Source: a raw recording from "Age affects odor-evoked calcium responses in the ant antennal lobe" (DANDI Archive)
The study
The authors image odour-evoked calcium signals in the antennal lobe of living clonal raider ants (Ooceraea biroi), and ask whether odour coding differs between young, nurse-like workers (about two weeks old) and older, forager-like workers (about two months old). Ants receive five general odorants and two alarm pheromones, at 3% or 48% in paraffin oil, or the solvent alone.

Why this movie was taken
It is one trial of that collection, not chosen for what it shows: a 15-day-old worker given 3% propionic acid, a general odorant, triggered from 2.4 to 7.4 s. GCaMP6s (ie1-DsRed, ObirOrco-QF2, 15xQUAS-GCaMP6s; clonal line B) reports calcium in Orco-positive olfactory sensory axons in the glomeruli. Right antennal lobe, two-photon; up is lateral, right is anterior. Top row: mean of 4 planes 25-70 µm deep; bottom row: 85-130 µm. Left: fluorescence; right: dF/F against the first 3 volumes (dark grey no change, brighter a rise, black a fall). 40 volumes, 1.21 s apart, 0 to 47.18 s; 0.385 µm per pixel. Only 8 of 33 planes are used, so some glomeruli are missed. Planes are aligned in x and y only; depth shifts can cause flicker or bright and dark mottling, and bleaching slow dimming.

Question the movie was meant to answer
Does calcium in the glomeruli change with 3% propionic acid in this young ant and, if so, where, when and for how long?

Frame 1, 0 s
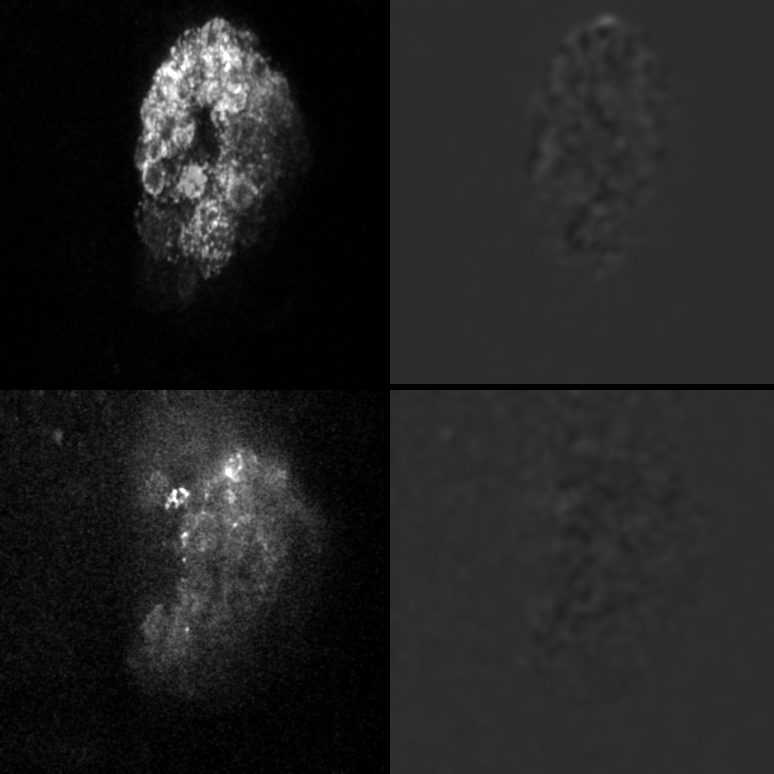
The sensory axons of the antennal lobe are at rest in this frame, 2.4 s before the odour trigger. Orco-positive olfactory neurons in the antenna send axons into the lobe, where axons of neurons sharing a receptor generally converge on one glomerulus and synapse with projection neurons and local interneurons. Odour binding to the receptor–Orco channels depolarises the neurons, and spikes reaching the terminals open calcium channels, so GCaMP6s reports the sensory input to each glomerulus rather than the lobe's output. Propionic acid, a small carboxylic acid, tests which inputs, if any, are tuned to it; in other insects many acids are detected largely by ionotropic receptors, which do not need Orco, so a sparse response would not be surprising.

In the shallower planes, labelled terminals pack into rounded glomeruli, some bright-rimmed, around an unlabelled core that probably holds other neurites or tracts. The deeper glomeruli are dimmer, partly from light scattering, with a few intense clusters along the posterior-lateral edge. Resting brightness reflects expression and axon density as well as calcium, so it does not identify active glomeruli. The dF/F is near zero, with only fine mottling, and this volume is itself part of the baseline.

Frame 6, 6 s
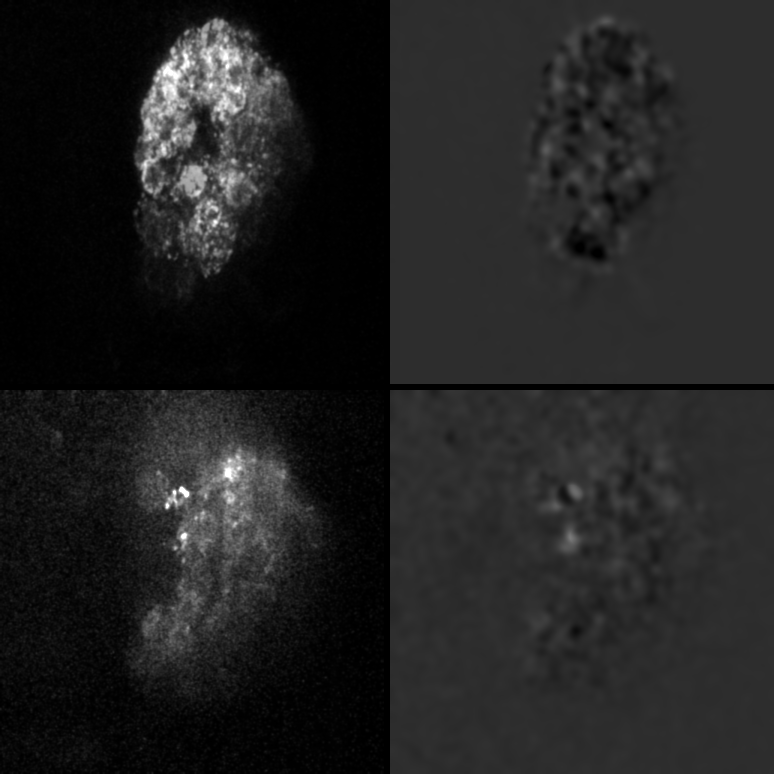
No glomerulus shows a convincing odour response 3.6 s after the trigger; the sensory axons seem to be carrying little extra Orco-dependent input in the sampled planes. A glomerulus receiving strong input should brighten as a whole and stay bright, because GCaMP6s decays over a second or more. Instead, the shallow glomeruli show fine bright and dark mottling that cuts across their borders, while some rims and puncta change shape, as expected if the brain moved slightly in depth.

In the deep planes, part of the intense posterior-lateral axon cluster rises beside a fall, and a small patch just medial to it brightens. The cluster's rise is already about 25% at 4 s, in the first volume after the trigger, drops to less than half at 5 s and returns at 6 s; the medial patch follows the same course, more weakly at first. That onset suits an odour response, but the joint dip within one volume, the neighbouring fall and jitter in the same axons before the trigger make movement the likelier cause. Weak input at either place remains possible.

The medial shallow terminals have dimmed since 4 s, most strongly now. Odour-suppressed spontaneous firing could lower their calcium, but a depth shift could do the same; recovery after odour offset would help separate these.

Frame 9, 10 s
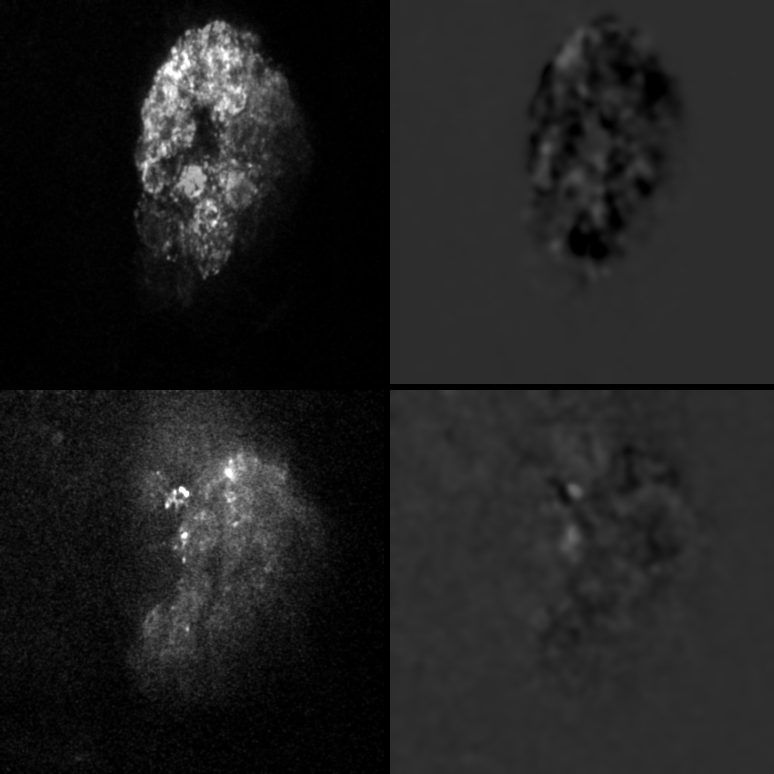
The Orco-positive axons pass through odour offset (7.4 s) without a clear calcium rise across any sampled glomerulus. A driven glomerulus should brighten as a whole and then fade, which in ant antennal-lobe output neurons can take from about a second to several seconds or longer (PMC2841603). Instead, the shallow mottling grows stronger in much the same places, with small rises and falls side by side across glomerular borders.

The medial terminals remain dim and the dark patch roughly doubles in area from 6 to 10 s, with no recovery about 2 s after the trigger ends. That weakens the idea of suppression confined to the odour period, although lingering odour or slow recovery could prolong it. By 10 s the anterior-lateral edge has also dimmed, as have the anterior deep terminals more faintly, while small puncta newly stand out in the deep axons. Together these fit a gradual depth shift, perhaps with some bleaching, better than receptor-specific inhibition.

The rise in the intense axon cluster is strongest at 7 s, about 30%, and is still above 20% at 10 s; the patch medial to it holds near 17–20%. Their timing is compatible with weak odour input. However, the bright axons posterior to the cluster's rise lose signal at the same time, so a shift of the axons through the sampled planes remains the likelier cause.

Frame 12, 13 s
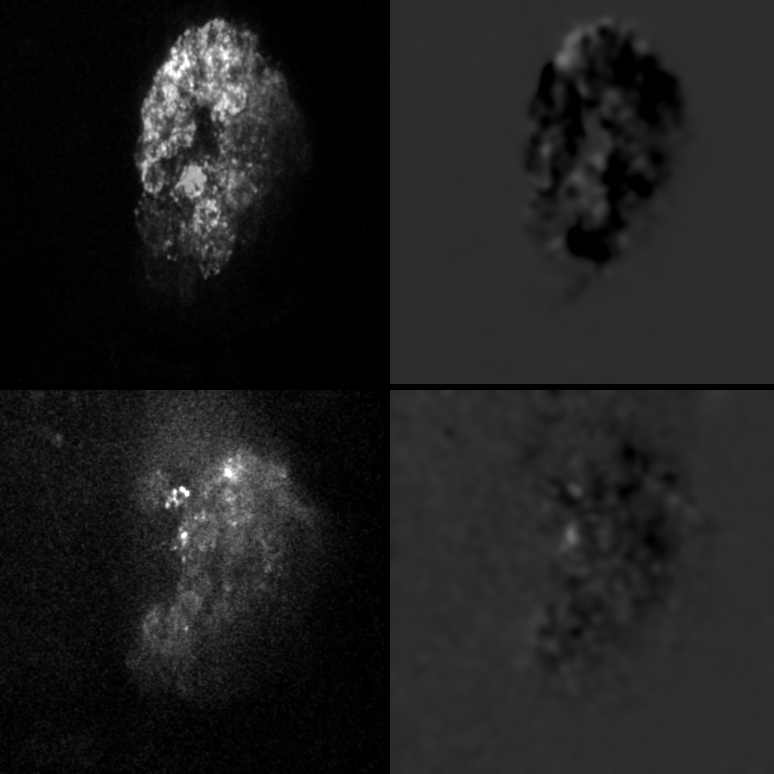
The sensory axons still show no clear odour-locked calcium rise across a glomerulus. Nearly 6 s after the trigger ended, the dominant change is a wider loss of signal. Shallow dimming deepens along the anterior and posterior edges and joins across neighbouring glomeruli, while the medial terminals stay dark. The rimmed glomerulus just anterior to the bright central one keeps fading, to about a quarter below its resting fluorescence by 13 s, and the deep anterior and medial terminals darken in patches.

Lasting inhibition could lower terminal calcium, for instance through GABAergic local neurons acting on sensory terminals, as in flies (PMC4994068). Yet the loss grows after offset, and round outlines become clearer in the medial deep planes as the shallow one fades. Different axons probably drift into the sampled planes, with bleaching perhaps contributing.

The small deep posterior patch stays near 20% from 11 to 13 s, while the rise in the intense cluster fades from above 20% to below 10% and the fall beside it remains. The fading rise has roughly the time course expected of a brief odour input, but it covers only part of a cluster that is now losing signal overall. Depth drift would explain both the fade and the net loss.

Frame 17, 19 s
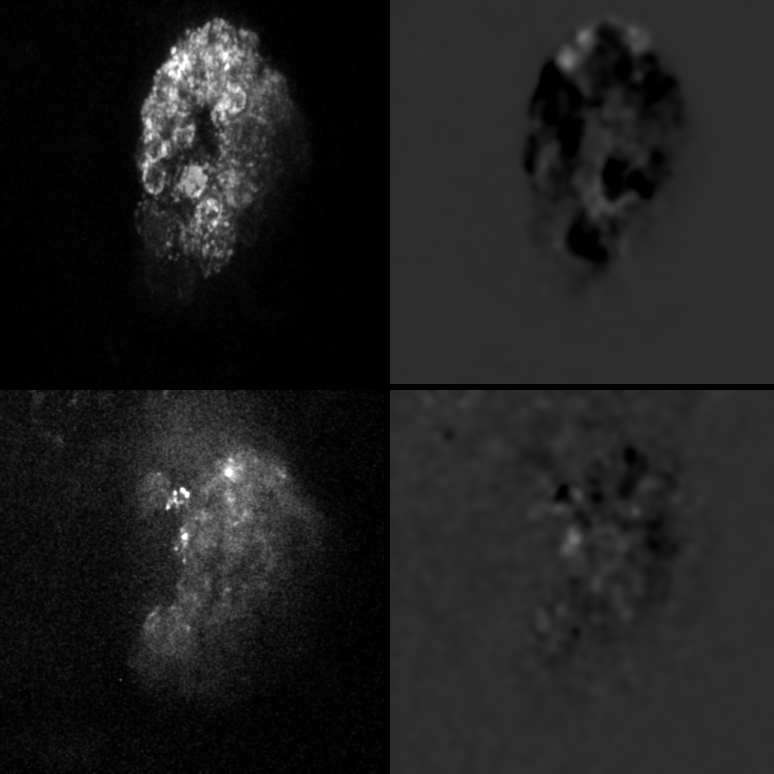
The sensory axons still show no odour-evoked calcium rise about 12 s after the trigger ended; instead, the sampled planes now seem to cut the glomeruli at a different level. Several shallow glomeruli, including one just anterior to the unlabelled core and another at the posterior edge, now show clearer bright rims around dim centres. In honeybees, branches of sensory axons from one sensillum type lie mainly in the outer region of each glomerulus (PMC4148592), so a section moving from its cap toward its middle would turn a filled disc into a ring without any change in firing.

The shallow losses gather into sharper patches along the posterior side, anterior to the bright central glomerulus and medially, while small rises persist at the lateral tip. The central glomerulus barely changes, arguing against uniform bleaching as the main cause. Deep medial dimming partly eases, which also weakens the idea of lasting inhibition there.

The rise in the intense axon cluster has gone by 15–16 s, leaving only loss. The small deep posterior patch persists, dipping at 17 s, and so outlasts the odour by about 12 s. Lasting input is possible, but persistence with brief dips also fits axons shifted into the sampled planes.

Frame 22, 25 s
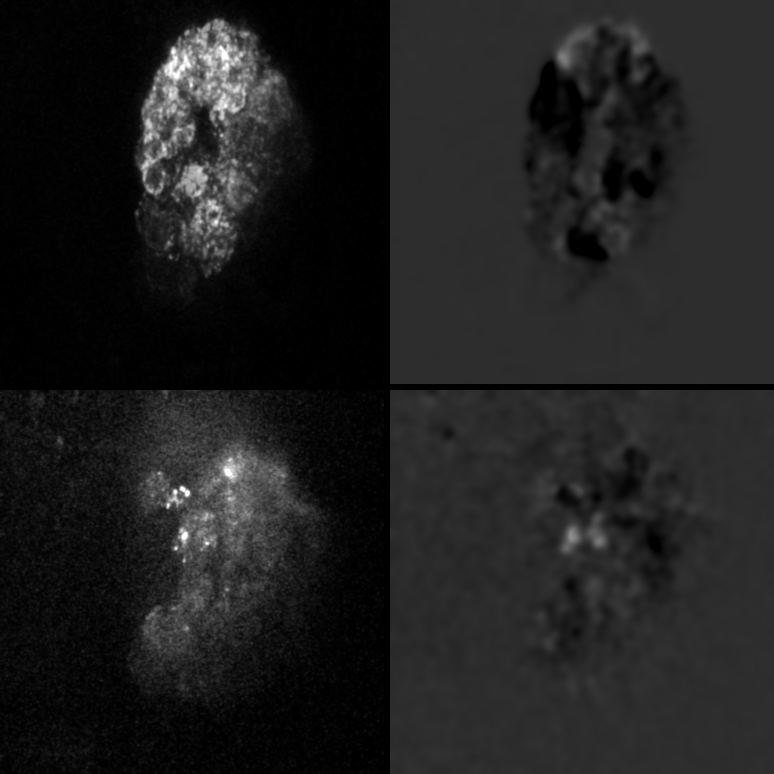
The sensory axons still give no sign of a response tied to the odour, but a second deep patch now brightens just anterior to the persistent posterior one. It first appears faintly at 23 s, nearly 16 s after the trigger ended, and strengthens through 25 s, while its neighbour also brightens. A late burst of spontaneous firing in one or two glomeruli could do this. However, the new signal comes with small bright puncta that were inconspicuous there at 19 s, and puncta also sharpen in the rounded glomerulus posterior to the intense axon cluster. Terminals at a different depth are therefore probably entering the sampled planes.

The shallow glomeruli fit the same reading: the ring anterior to the unlabelled core loses its clear outline, while rings at the posterior edge stay distinct. Losses ease in places, with the patch anterior to the central glomerulus splitting in two, but the strongest persist. This piecemeal change again argues against coordinated recovery from inhibition.

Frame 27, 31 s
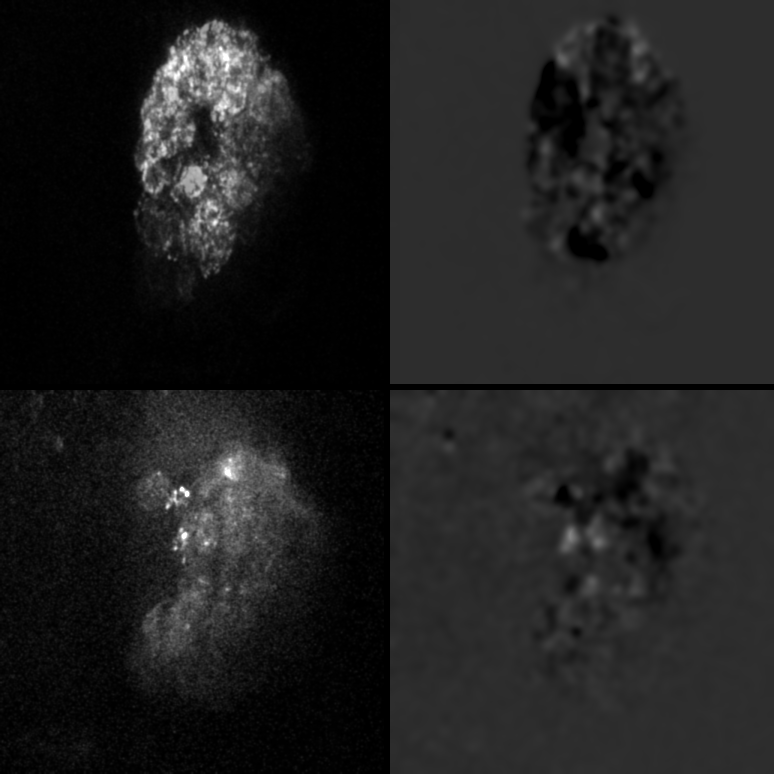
The sensory axons still show no odour-evoked rise 24 s after the trigger ended, and the shallow losses now look reversible in a way that fits movement better than inhibition. The medial terminals, dark since early in the recording, recover about half of their loss within one volume at 28 s, darken partly at 29–30 s and are strongly dark again at 31 s. As they recover, the two losses anterior to the bright central glomerulus merge, then separate again by 31 s. Local disinhibition could raise calcium this fast, but the anatomy changes too: the rings along the posterior edge are clear through 30 s, then most become mottled and partly filled at 31 s, although the most medial one keeps its outline. These glomeruli brighten just as the medial terminals darken.

The brain therefore probably moves back and forth in depth, perhaps with muscle contractions or haemolymph pumping, rather than only drifting.

The two deep patches peak at 27 s, the posterior one near 40%, and remain near 25% at 31 s. So late a peak is hard to attribute to the odour pulse.

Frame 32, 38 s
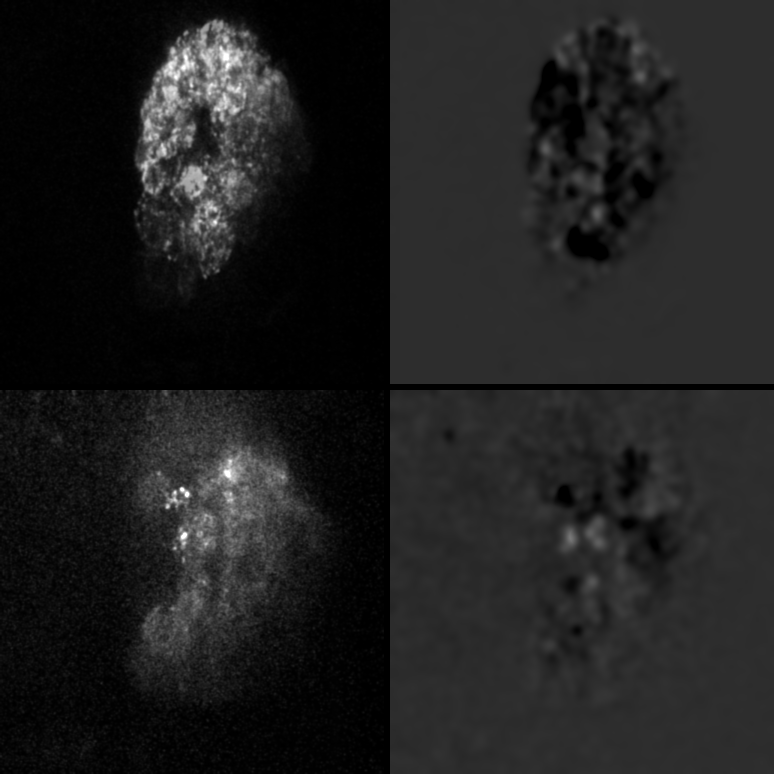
The Orco-positive axons still show no odour-evoked calcium rise 30 s after the trigger ended, and the shallow terminals now change in opposite directions depending on where they lie. At 33 s and again at 36 s, the medial loss eases while the posterior loss becomes larger and more solid. At 34–35 s and 38 s, the medial terminals darken strongly again as the posterior loss breaks up and fine mottling returns between glomeruli.

Local inhibition shifting between glomeruli could produce such opposition, but its repetition within one or two volumes, together with the changing mottling, fits better with the brain rocking or moving in depth. Each region would then exchange bright terminals for dimmer ones at different moments. Muscle contraction or haemolymph pumping is a possible cause, but volumes 1.21 s apart cannot show its true rhythm.

The deep planes do not simply follow these swings. The anterior patch declines by about a third, the posterior one drops to less than half at 35 s and partly recovers, and the loss in the intense axon cluster stays steady. They may reflect a slower, more lasting displacement, though sustained spontaneous activity in the patches cannot be excluded.

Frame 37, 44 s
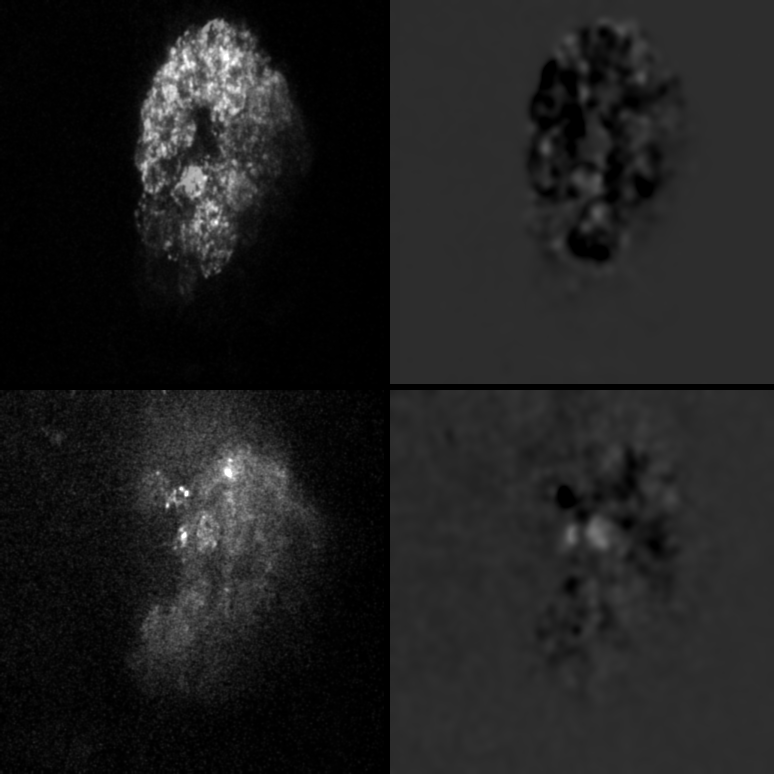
The sensory axons still show no odour-locked calcium rise, but the more anterior of the two deep patches now becomes stronger and rounder, closer to the extent of a single small glomerulus. It fills out at 41 s and persists to 44 s, over 33 s after the trigger ended. Spontaneous firing in one receptor's axons could raise a whole glomerulus this way. However, that glomerulus also shows a sharper rim of puncta, while the rounded medial deep glomerulus loses its outline and dims in patches, so a new depth probably still explains most of it.

The posterior patch nearly disappears at 41 s and partly returns by 44 s. The shallow terminals swing at the same time: the medial loss shrinks at 40–41 s while the ringed posterior glomeruli dim, then the medial loss enlarges again. This coincidence fits movement, although it does not establish that depth and surface shift together.

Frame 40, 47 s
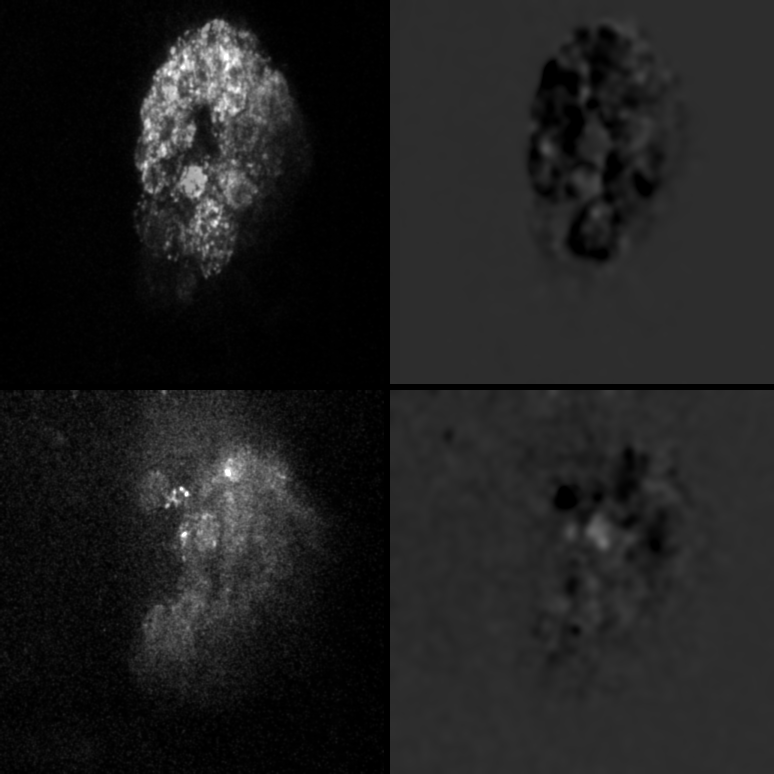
The sensory axons end the trial without a recognisable response to 3% propionic acid: no sampled glomerulus brightened as a whole around the 2.4–7.4 s pulse and then decayed. Movement still dominates nearly 40 s after the trigger ended. By 47 s the medial shallow loss has become a dark border around a partly recovered middle, the posterior loss is more solid, and the glomerulus anterior to the bright central one regains a clear rim. The posterior deep patch falls close to baseline by 45 s and stays there apart from a slight flicker, whereas the anterior one persists only slightly reduced; sustained spontaneous firing there remains possible, but its onset was far too late for a brief odour response.

This ant may detect the acid mainly through Orco-independent ionotropic receptors, as mosquitoes do for many carboxylic acids (PMC10313001), or 3% may drive these axons too weakly. The two receptor systems need not be fully separate, since some Orco neurons of another ant also express the ionotropic co-receptor Ir8a (PMC11160473). Equally, a responsive glomerulus could lie in an unsampled plane, or movement could hide a small signal, so one trial cannot establish insensitivity.

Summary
In the ant's antennal lobe, Orco-positive sensory axons deliver odour input to glomeruli, where spikes open terminal calcium channels and brighten GCaMP6s. In this trial no glomerulus showed a clear odour-locked rise. At 0 s the lobe was at rest. Through the pulse (2.4–7.4 s) and just after it, small rises and falls lay side by side across glomerular borders, part of a deep axon cluster rose briefly beside a fall (4 to about 13 s), and the medial shallow terminals dimmed without recovering at offset. From about 8 to 15 s, losses grew and merged along the posterior edge and anterior to the bright central glomerulus, then held there while the anterior-lateral loss slowly eased; by 19 s some filled glomeruli had become rings. From 28 s the medial loss repeatedly eased and returned, while ringed posterior glomeruli changed in the opposite direction. Two deep patches rose: the posterior one from 4 s, staying mostly at 15–25% with a peak at 27 s and brief dips, and nearing baseline by 45 s; the anterior one began at 23 s and persisted to 47 s. Because outlines and puncta changed with the signals, movement in depth probably explains most of this, though local inhibition or spontaneous firing may contribute.

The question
I saw no convincing glomerular response to 3% propionic acid. No sampled glomerulus brightened as a whole around 2.4–7.4 s and then decayed. The best-timed candidate was a rise of up to about 30% in part of the intense deep axon cluster, starting in the first volume after the trigger and gone by about 15 s. It lay beside a fall, nearly vanished for one volume, and a rise at the same place also followed isopropanol in this ant, so it is more likely movement than acid-specific input. The posterior deep patch began equally early but outlasted the pulse by over 30 s; the rise from 23 s is too late. The medial loss outlasted the pulse and fluctuated later (28–47 s), so odour-evoked suppression is unsupported. Another 3% propionic acid trial in this ant also gave no clear whole-glomerulus rise, whereas with isopropanol one shallow glomerulus brightened as a whole by about 12% at 6 s and faded over some 20 s; the same glomerulus did not brighten here. The movie answers only partly: it argues against a strong, widespread response in these planes, but movement could hide a weak one, unsampled glomeruli may respond, and odour delivery cannot be verified here.

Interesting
1. The anterior deep patch approached the extent of one glomerulus by 41–44 s and persisted to 47 s. Spontaneous firing in one receptor's axons could do this, but new puncta favour movement; confidence in activity is low. Full-depth imaging with a calcium-insensitive fluorophore in the same axons, repeated without odour, would separate them.

2. Several shallow glomeruli alternate between bright-rimmed rings and more filled discs (19–31 s). Sensory terminals may occupy an outer layer, leaving the core to other neurites, as described for one class of sensory axons in honeybees (PMC4148592); I am moderately sure. Co-labelling projection neurons and a presynaptic protein in fixed brains would test it.

3. The deep posterior-lateral cluster has much coarser, brighter puncta than its neighbours, visible from 0 to 47 s. These could be large varicosities, bundled axons or strongly expressing neurons. The contrast is clear, its cause unknown. High-resolution stacks, axon tracing and electron microscopy, compared across ants, could distinguish these.

